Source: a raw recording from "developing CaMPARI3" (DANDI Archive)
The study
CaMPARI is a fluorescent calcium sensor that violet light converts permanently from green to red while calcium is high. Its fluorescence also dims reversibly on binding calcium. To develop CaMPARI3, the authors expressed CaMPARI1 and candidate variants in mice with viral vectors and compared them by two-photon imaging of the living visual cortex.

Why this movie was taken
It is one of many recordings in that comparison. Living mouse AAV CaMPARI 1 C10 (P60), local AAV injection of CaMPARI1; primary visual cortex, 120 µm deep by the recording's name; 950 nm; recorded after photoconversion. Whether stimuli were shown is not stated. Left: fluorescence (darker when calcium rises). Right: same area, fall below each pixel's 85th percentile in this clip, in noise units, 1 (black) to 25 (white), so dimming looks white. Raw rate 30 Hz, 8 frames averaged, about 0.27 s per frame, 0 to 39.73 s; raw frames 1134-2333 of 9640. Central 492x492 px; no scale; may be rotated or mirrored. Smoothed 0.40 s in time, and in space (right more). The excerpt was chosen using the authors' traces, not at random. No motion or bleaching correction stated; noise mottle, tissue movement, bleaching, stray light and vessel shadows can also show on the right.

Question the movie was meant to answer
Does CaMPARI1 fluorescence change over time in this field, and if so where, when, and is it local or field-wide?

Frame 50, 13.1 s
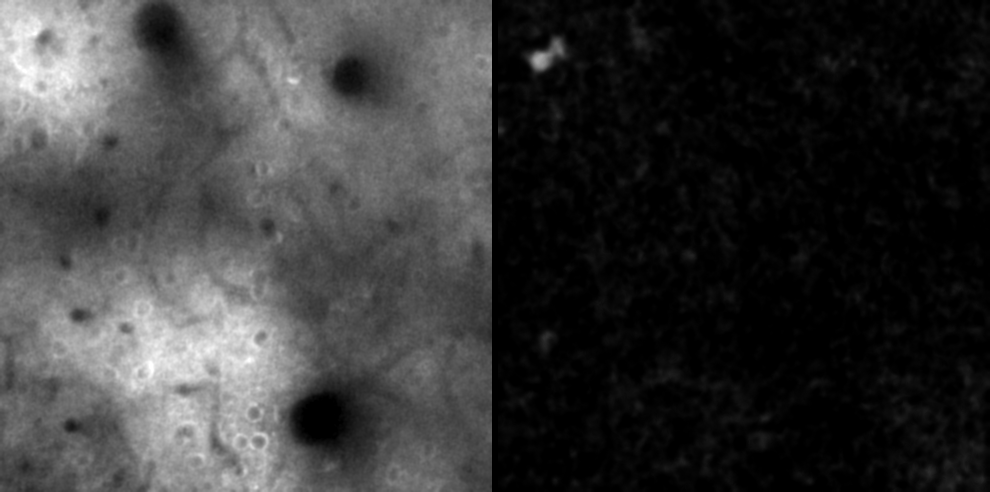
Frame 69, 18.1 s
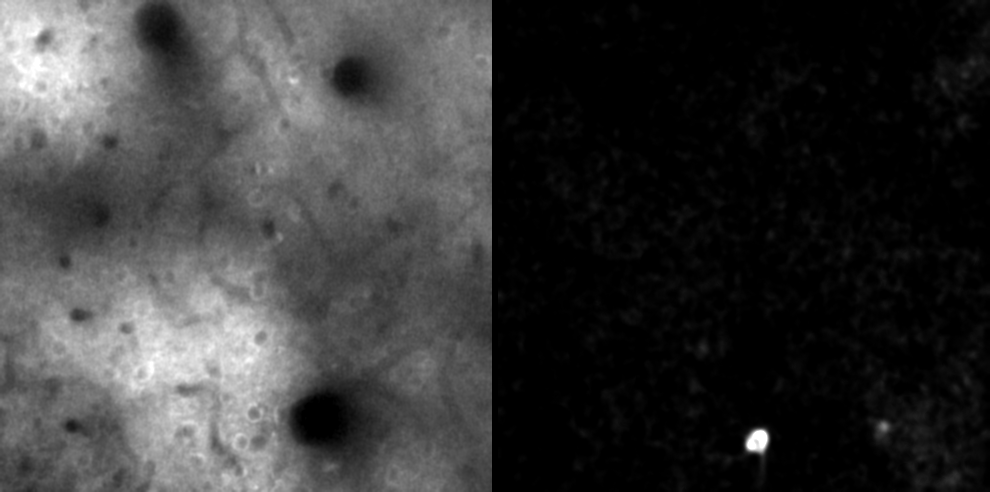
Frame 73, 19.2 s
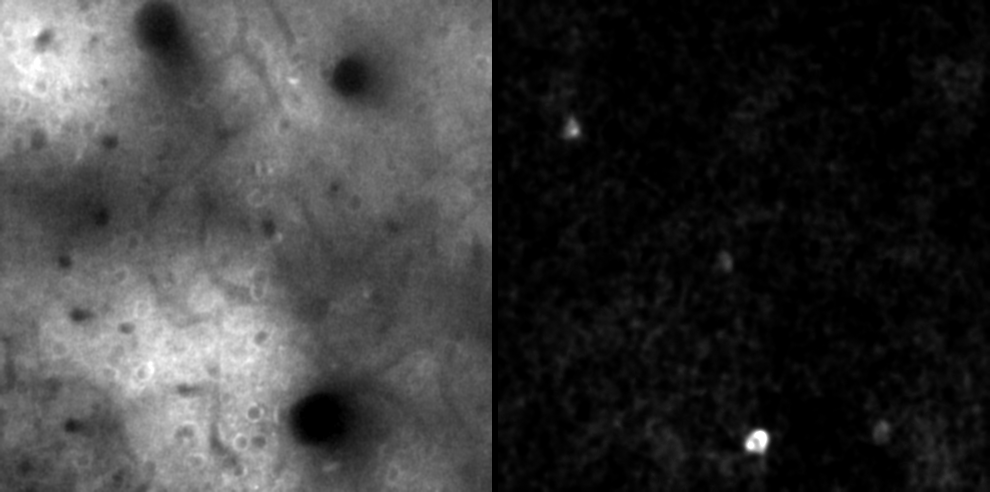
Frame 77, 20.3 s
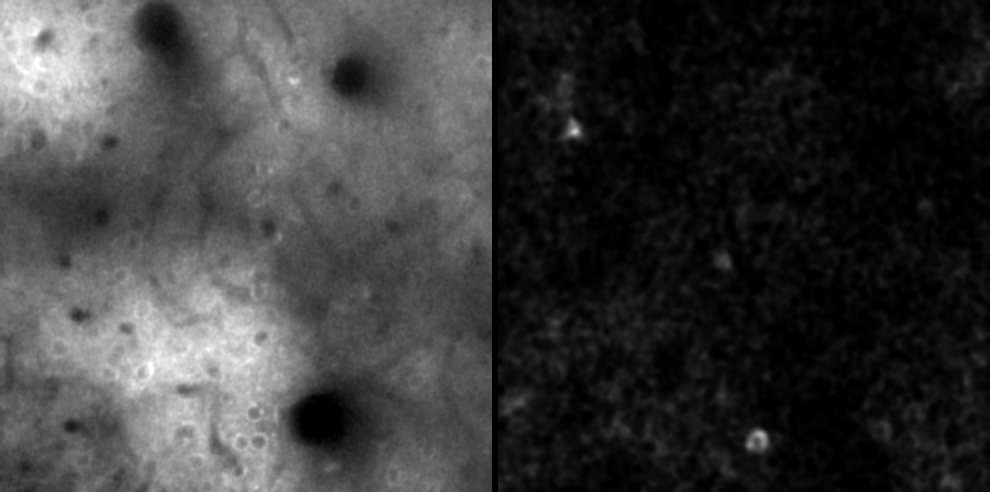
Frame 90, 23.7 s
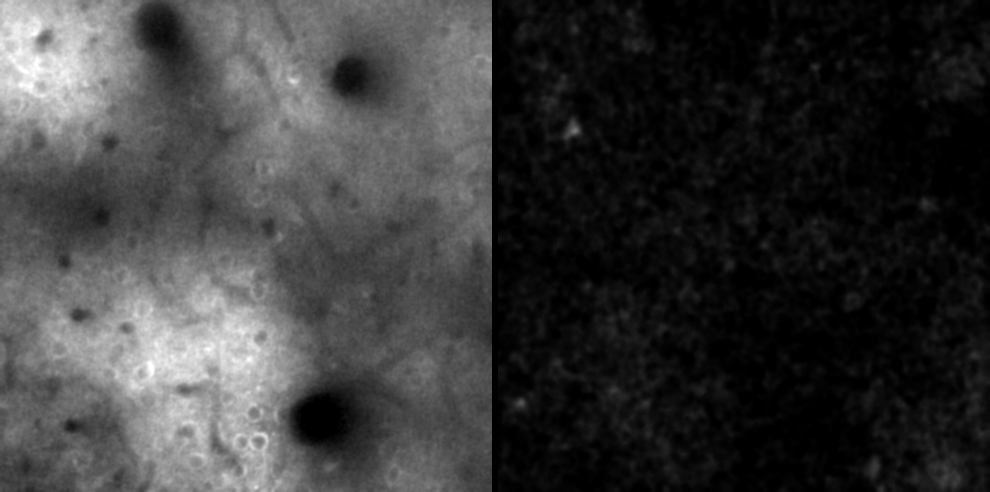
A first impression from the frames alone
One cell repeats about every 11 to 12 s, roughly half a cycle out of step with the neuropil waves. Seen: the same site dims from about 12.5 to 13 s, from 24.0 s and from 35.7 s, each time as a pure fall that reverses. The field-wide waves that the notes treat as timed begin near 6.5, 18 and 30 s. The cell therefore keeps nearly the same spacing but starts about 6 s later each time. The off-cycle 14 s neuropil wave coincides with its first event, and the long third neuropil plateau ends only after its third event. A small mid-field cell joins it near 13.6 and 36 s but was not clearly seen near 24.5 s. Inference: a hidden cycle may have two phases, for example an offset or late response, or a second stimulus epoch. That could account for the 14 s wave, which a single onset per cycle does not. Only three events are available, so chance spacing is possible.

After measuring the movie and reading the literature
One neuron fires between field-wide waves
In a mouse's visual cortex, one neuron and two partner spots became active three times about 11 seconds apart, each time in the gap of a 12-second rhythm that probably comes from a visual stimulus, but three events are too few to say whether that rhythm times them.

What cannot be tested comes first: whether a stimulus times this cell. There is no log, and only 40 s of the recording, three full cycles, is available.

The cell itself is real. One soma-sized spot in the upper bright region dims and recovers 3 of 3 times as described, at 12.7, 24.0 and 35.3 s (half-depth), by 11-17 % against its neuropil and in the same place. The neighbouring vessel does not dip with it and the field moves 0.1 px. The other lobe of the two-lobed patch is a different site, active in 1 of 3 events.

Two details change. A fourth, weaker event begins at 5.4 s; 0 of 452 random spots dip as much at that moment, though it is small beside the clip's largest random dips. So only 2 of 3 intervals are equal. And the mid-field partner joins all three main events, as does a third site.

Put into raw frame numbers, all six recordings, from four animals, show a field-wide fall at frame 232-273 of a 360-frame (12-s) cycle counted from the start of acquisition: 20 of 20 cycles, against at most 15 of 20 when each movie is shifted at random. Something tied to acquisition must drive it. Two earlier CaMPARI papers used 4-s gratings with 8-s blanks (PMC9871923, PMC6202339), so I infer gratings. An optical gain artefact at the same clock is unlikely but not excluded, and the file length is not a whole number of cycles.

Against this clock the cell's three main events fall in the three presumed blanks, and each comes earlier: steepest falls at 73, 57 and 41, with the field's at 265, 265 and 273. The shift survives every setting tried for this cell and its partner. But the sites fire together, so it is one run of three, and a run of three decreases by chance once in six. I therefore cannot say the cell is free of the clock. Avoiding the stimulus three times has a 30 % chance; one event in each of three blanks 6.6 %.

I lean to spontaneous group activity between stimuli, of the kind known in lightly anaesthetised V1 (PMC4338011), at about 50 %; a post-stimulus response with variable latency follows at about 35 %. Field falls about 3 s after presumed offset are somewhat common (11 of 22), which favours the rival, but shifted data do as well. A second stimulus epoch has little support.

Processing did not make the events: 8-frame averaging and 0.4-s smoothing cannot create dips lasting seconds, the left panel carries no baseline subtraction, and white clipping only shrinks them. The excerpt was picked for its clearest dip, so activity here is not typical, and three matching gaps may be luck.

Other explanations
1. Post-stimulus (off or rebound) response with variable latency, about 35 %. For: one event per blank in 3 of 3; half-depth onsets 2.5, 1.8, 1.1 s after presumed offset; field falls across the six movies are also commoner at 72-112 (11 of 22 windows) than at 0-72 (2 of 43); a near-offset site in movie 370. Against: 5.4 s event; 1.4 s latency range; 11 of 22 is no more than shifted data reach in their best window (mean 57 %).
2. Second stimulus epoch in the cycle, about 5 %. Against: no second window approaches the 19 of 20 of the first (next 11 of 22).
3. Intrinsic 11.3-s oscillator, about 7 %. For: two equal intervals (about 1 % with three random events). Against: 7.2 s interval; with four events about 3 %; about ten multi-event sites were available.
4. Motion, vessel or display artefact behind A, about 3 %. Against: shifts of 0.1 px, vessel flat at A's events, three separated sites.

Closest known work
Nearest opened: PMC9871923 (passages read): CaMPARI1, V1, 950 nm, 30 fps, 512x512, 4-s gratings with 4 or 8 s grey, lightly anaesthetised. Same experiment type; only stimulus-evoked dimming scored. Left as new: a CaMPARI1 cell group seen repeatedly in the blank.
PMC6202339 (passages read): CaMPARI2, 4-s gratings plus 8-s blank, 950 nm; same 12-s cycle; no blank-period cells in the passages read.
PMC4338011 (passages read): spontaneous pairwise correlations in V1 rise under isoflurane and visual stimulation lowers them; same kind of co-activity, different dye, nothing on timing against a cycle.
Not opened, abstracts only: PMC5519560 (visually driven neuropil), PMC8376248 (V1 ensembles), PMC9072422 (ON/OFF domains in mouse V1).

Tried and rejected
Not runnable: folding A over all 9640 raw frames, and alignment to a stimulus log; only 1200 raw frames (12 %) are available. These are the tests the timing claim needs.
Motion and vessel leakage as the cause: rejected.
Fixed second phase: strict event histogram shows a loose second cluster at about 60-140 in the main movie, not clearly in others; field falls show 11 of 22 at 72-112, within what shifted data give. My earlier statement that blank falls are scattered was too strong.
Positive control: movie 370 has several sites locked to presumed onset (R 0.96-1.00); A over its three main events also gives R 0.96 and over four about 0.5, so the control does not by itself mark A as unlocked.
Co-active sites: 20 subsampled points at r>0.6 unshifted, at most 9 for shifts of 12 frames or more, suggestive only.
Gain or laser dips as the cause of the field clock: absolute swing is smaller in the darkest 2 % of pixels than in bright tissue (7.8 against 36.3 units in main), but detector offset is unknown, so not excluded.
The detector's strict threshold found no events in 577.

